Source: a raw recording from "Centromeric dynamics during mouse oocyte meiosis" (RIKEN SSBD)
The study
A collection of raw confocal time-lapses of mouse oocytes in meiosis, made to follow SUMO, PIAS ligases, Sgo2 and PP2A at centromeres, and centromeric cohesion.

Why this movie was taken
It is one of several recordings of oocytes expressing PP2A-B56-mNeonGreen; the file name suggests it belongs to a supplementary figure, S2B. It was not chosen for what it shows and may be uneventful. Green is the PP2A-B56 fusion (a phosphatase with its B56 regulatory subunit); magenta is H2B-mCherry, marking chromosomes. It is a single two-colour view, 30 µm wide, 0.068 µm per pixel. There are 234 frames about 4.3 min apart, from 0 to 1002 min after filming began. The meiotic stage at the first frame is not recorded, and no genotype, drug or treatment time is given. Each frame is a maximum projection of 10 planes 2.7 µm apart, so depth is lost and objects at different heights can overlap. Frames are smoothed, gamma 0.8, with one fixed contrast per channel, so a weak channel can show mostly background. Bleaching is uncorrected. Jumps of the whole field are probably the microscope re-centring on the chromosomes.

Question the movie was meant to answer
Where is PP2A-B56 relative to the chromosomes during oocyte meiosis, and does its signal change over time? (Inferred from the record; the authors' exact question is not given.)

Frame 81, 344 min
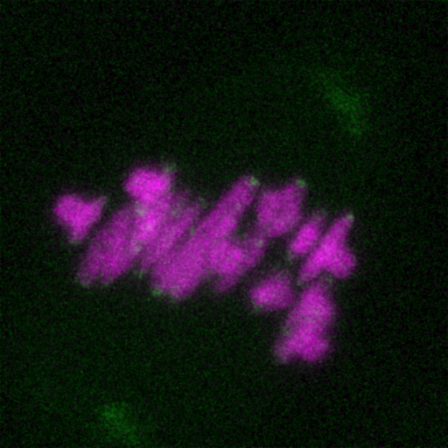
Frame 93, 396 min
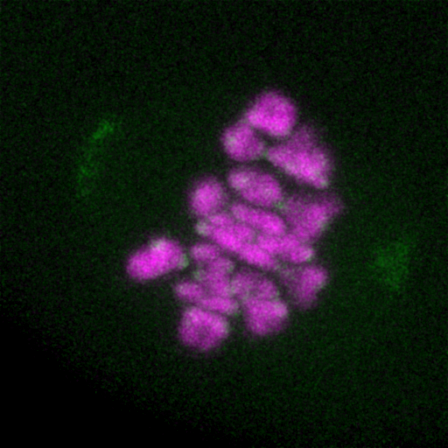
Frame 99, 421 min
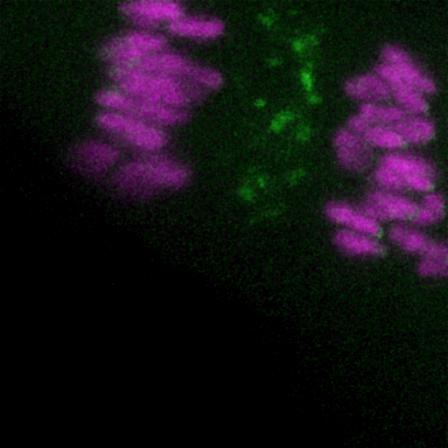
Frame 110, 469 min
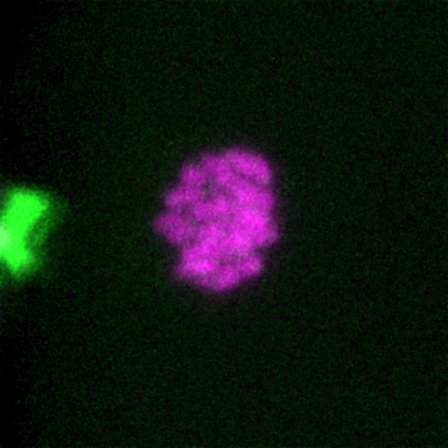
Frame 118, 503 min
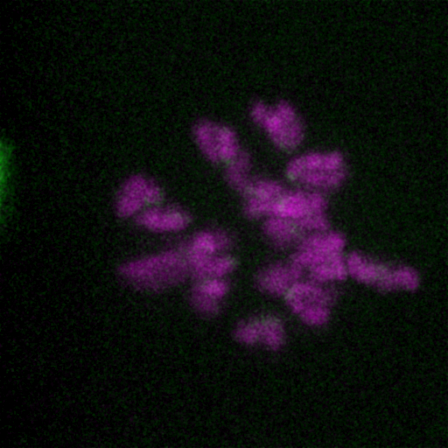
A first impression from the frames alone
Chromosomal PP2A-B56 falls at anaphase I and returns as the clump opens. Seen: about 50 foci at 408-413 min become fewer and dimmer by 421 min, only about a dozen weak ones remain at 430 min while chromosomes are still separate, and foci reappear at 477-482 min. The early loss precedes clumping, so overlap cannot explain it. Known: protected Rec8 must survive to meiosis II, and Sgo2 is reported to leave at meiosis I exit. Inference: protection may need little or no PP2A once separase is shut off, or an undetected weak pool may suffice. The gap of about 50 min is a natural window in which to ask when protection is needed.

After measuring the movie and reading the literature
Cohesion-guarding phosphatase leaves, then returns between egg divisions
In two of two mouse eggs that could be followed, the tagged phosphatase thought to guard the glue between sister chromosomes largely faded from the chromosomes after the first division and returned within about an hour, a gap already described for its partner protein Sgo2.

The tests that would show what this gap means cannot be run on these movies: there is no centromere marker, Sgo2 signal, separase sensor or PP2A inactivation. The test of the reader's key step, an early loss before clumping, came out against it in the main movie.

In meiosis I, PP2A-B56 brought by Sgo2 is thought to keep centromeric Rec8 uncleavable so that sisters stay together until meiosis II. The reader saw the fusion leave the chromosomes at anaphase I and return about 50 min later.

A dip and return are present in 2 of 2 oocytes that could be followed. In the main movie foci fall from 86 (both sets) at 408 min to 11-20 on the retained set at 439-473 min, then 29 at 482 min and 68 at 589 min. Return is visible by eye from 477-482 min. L13 shows the same, with 0-4 foci at 464-494 min and 7-11 at 499-525 min. L5 and L6 lost their chromosomes from view before anaphase.

Could the projection have produced it? I modelled half a metaphase set, dimmed by H2B and compressed to the observed area. At 421-430 min, 3 of 3 main-movie frames fit this without any loss, so the reader's '50 to a dozen' largely compares two dimming sets with one. At 434-473 min, 10 of 10 frames fall below the prediction, and in L13 at 464-494 min 8 of 8 do, with chromosomes spread as an open rosette. Halving, dimming and flat compression therefore do not explain the later dip; stacking in depth within the main-movie clump remains possible.

Evidence against a clean on-off story: foci per area barely recover at 490-499 min in the main movie, faint peaks dip less than bright ones, L13's return is small, and a haze remains. The signal is reduced, not shown to be absent.

The best explanation is ordinary removal and reloading of the Sgo2-PP2A module, perhaps with competition from the midzone. The nearest paper opened, PMC12436617, states that Sgo2 leaves pericentromeres at meiosis I exit and is recruited again, proposes undetectably low Sgo2 or the SUMO pathway as what keeps cohesin meanwhile, and shows that separase must be inhibited in this window. Spermatocytes show the same for SGOL2. Ding et al. 2018, cited there, is the probable source and was not available. What is left is the live B56 timing in two oocytes, probably already in its Figure S2B.

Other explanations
1. Depth dimming plus losing half the chromosomes from view: sufficient for 421-430 min in the main movie (3 of 3 frames in range), insufficient for 434-473 and for L13 464-494. About 10% as the main cause of the dip.
2. Projection and compaction hiding foci: the main retained set covers 0.76-1.18 of a half metaphase area at 434-473 min and modelled compression still predicts more foci; L13 covers 1.28-1.62, so it is not compressed in projection. The model cannot mimic stacking in depth or scattering in the clump. About 10%.
3. Competition from the midzone and midbody pool of the fusion, presumably overexpressed: timing fits; foci return while the midbody is still bright, which argues against simple depletion. About 15%, possibly alongside the main explanation.
4. Bleaching: excluded as the sole cause by the return.
5. Foci falling between 2.7 µm planes: affects all stages; a stage-specific effect from chromosome orientation is not excluded. Under 5%.

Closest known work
Nearest opened: PMC12436617. Same: mouse oocytes; Sgo2 displaced at meiosis I exit and recruited again towards metaphase II; asks how pericentromeric cohesin survives and names undetectably low Sgo2 or the SUMO pathway (Ding 2018); tests separase inhibition in the window. Differs: the statement is about Sgo2, not a B56 fusion followed live. Left as new: at most the live timing of B56 in two oocytes, probably already in Ding 2018.
PMC2652116 (opened): mouse spermatocytes; SGOL2 undetectable by the telophase I to interkinesis transition and reloaded. Differs: males, fixed cells, no PP2A-B56 in the passages read.
PMC8629431 (opened): centromeric Rec8 cleaved by late telophase I, pericentromeric Rec8 survives; no B56 dynamics in the passages read.
PMC8013787, PMC5612927, PMC7072534, all opened: Sgo2 and PP2A background; no B56 timing through telophase I in the passages read.
Ding 2018: not available, not opened.

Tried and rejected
The first count included midzone and midbody signal, inflating L13; replaced by a check. Its low threshold was noise-dominated. Negative peaks reach 51 at 400 min because dips between real foci count, so they were not used as a noise floor. Raw before-and-after counts were rejected because they compare two chromosome sets with one; half-set, dimming and compression controls replaced them. Not possible here: a centromere marker, single z-planes, Sgo2 or separase imaging, PP2A inactivation.

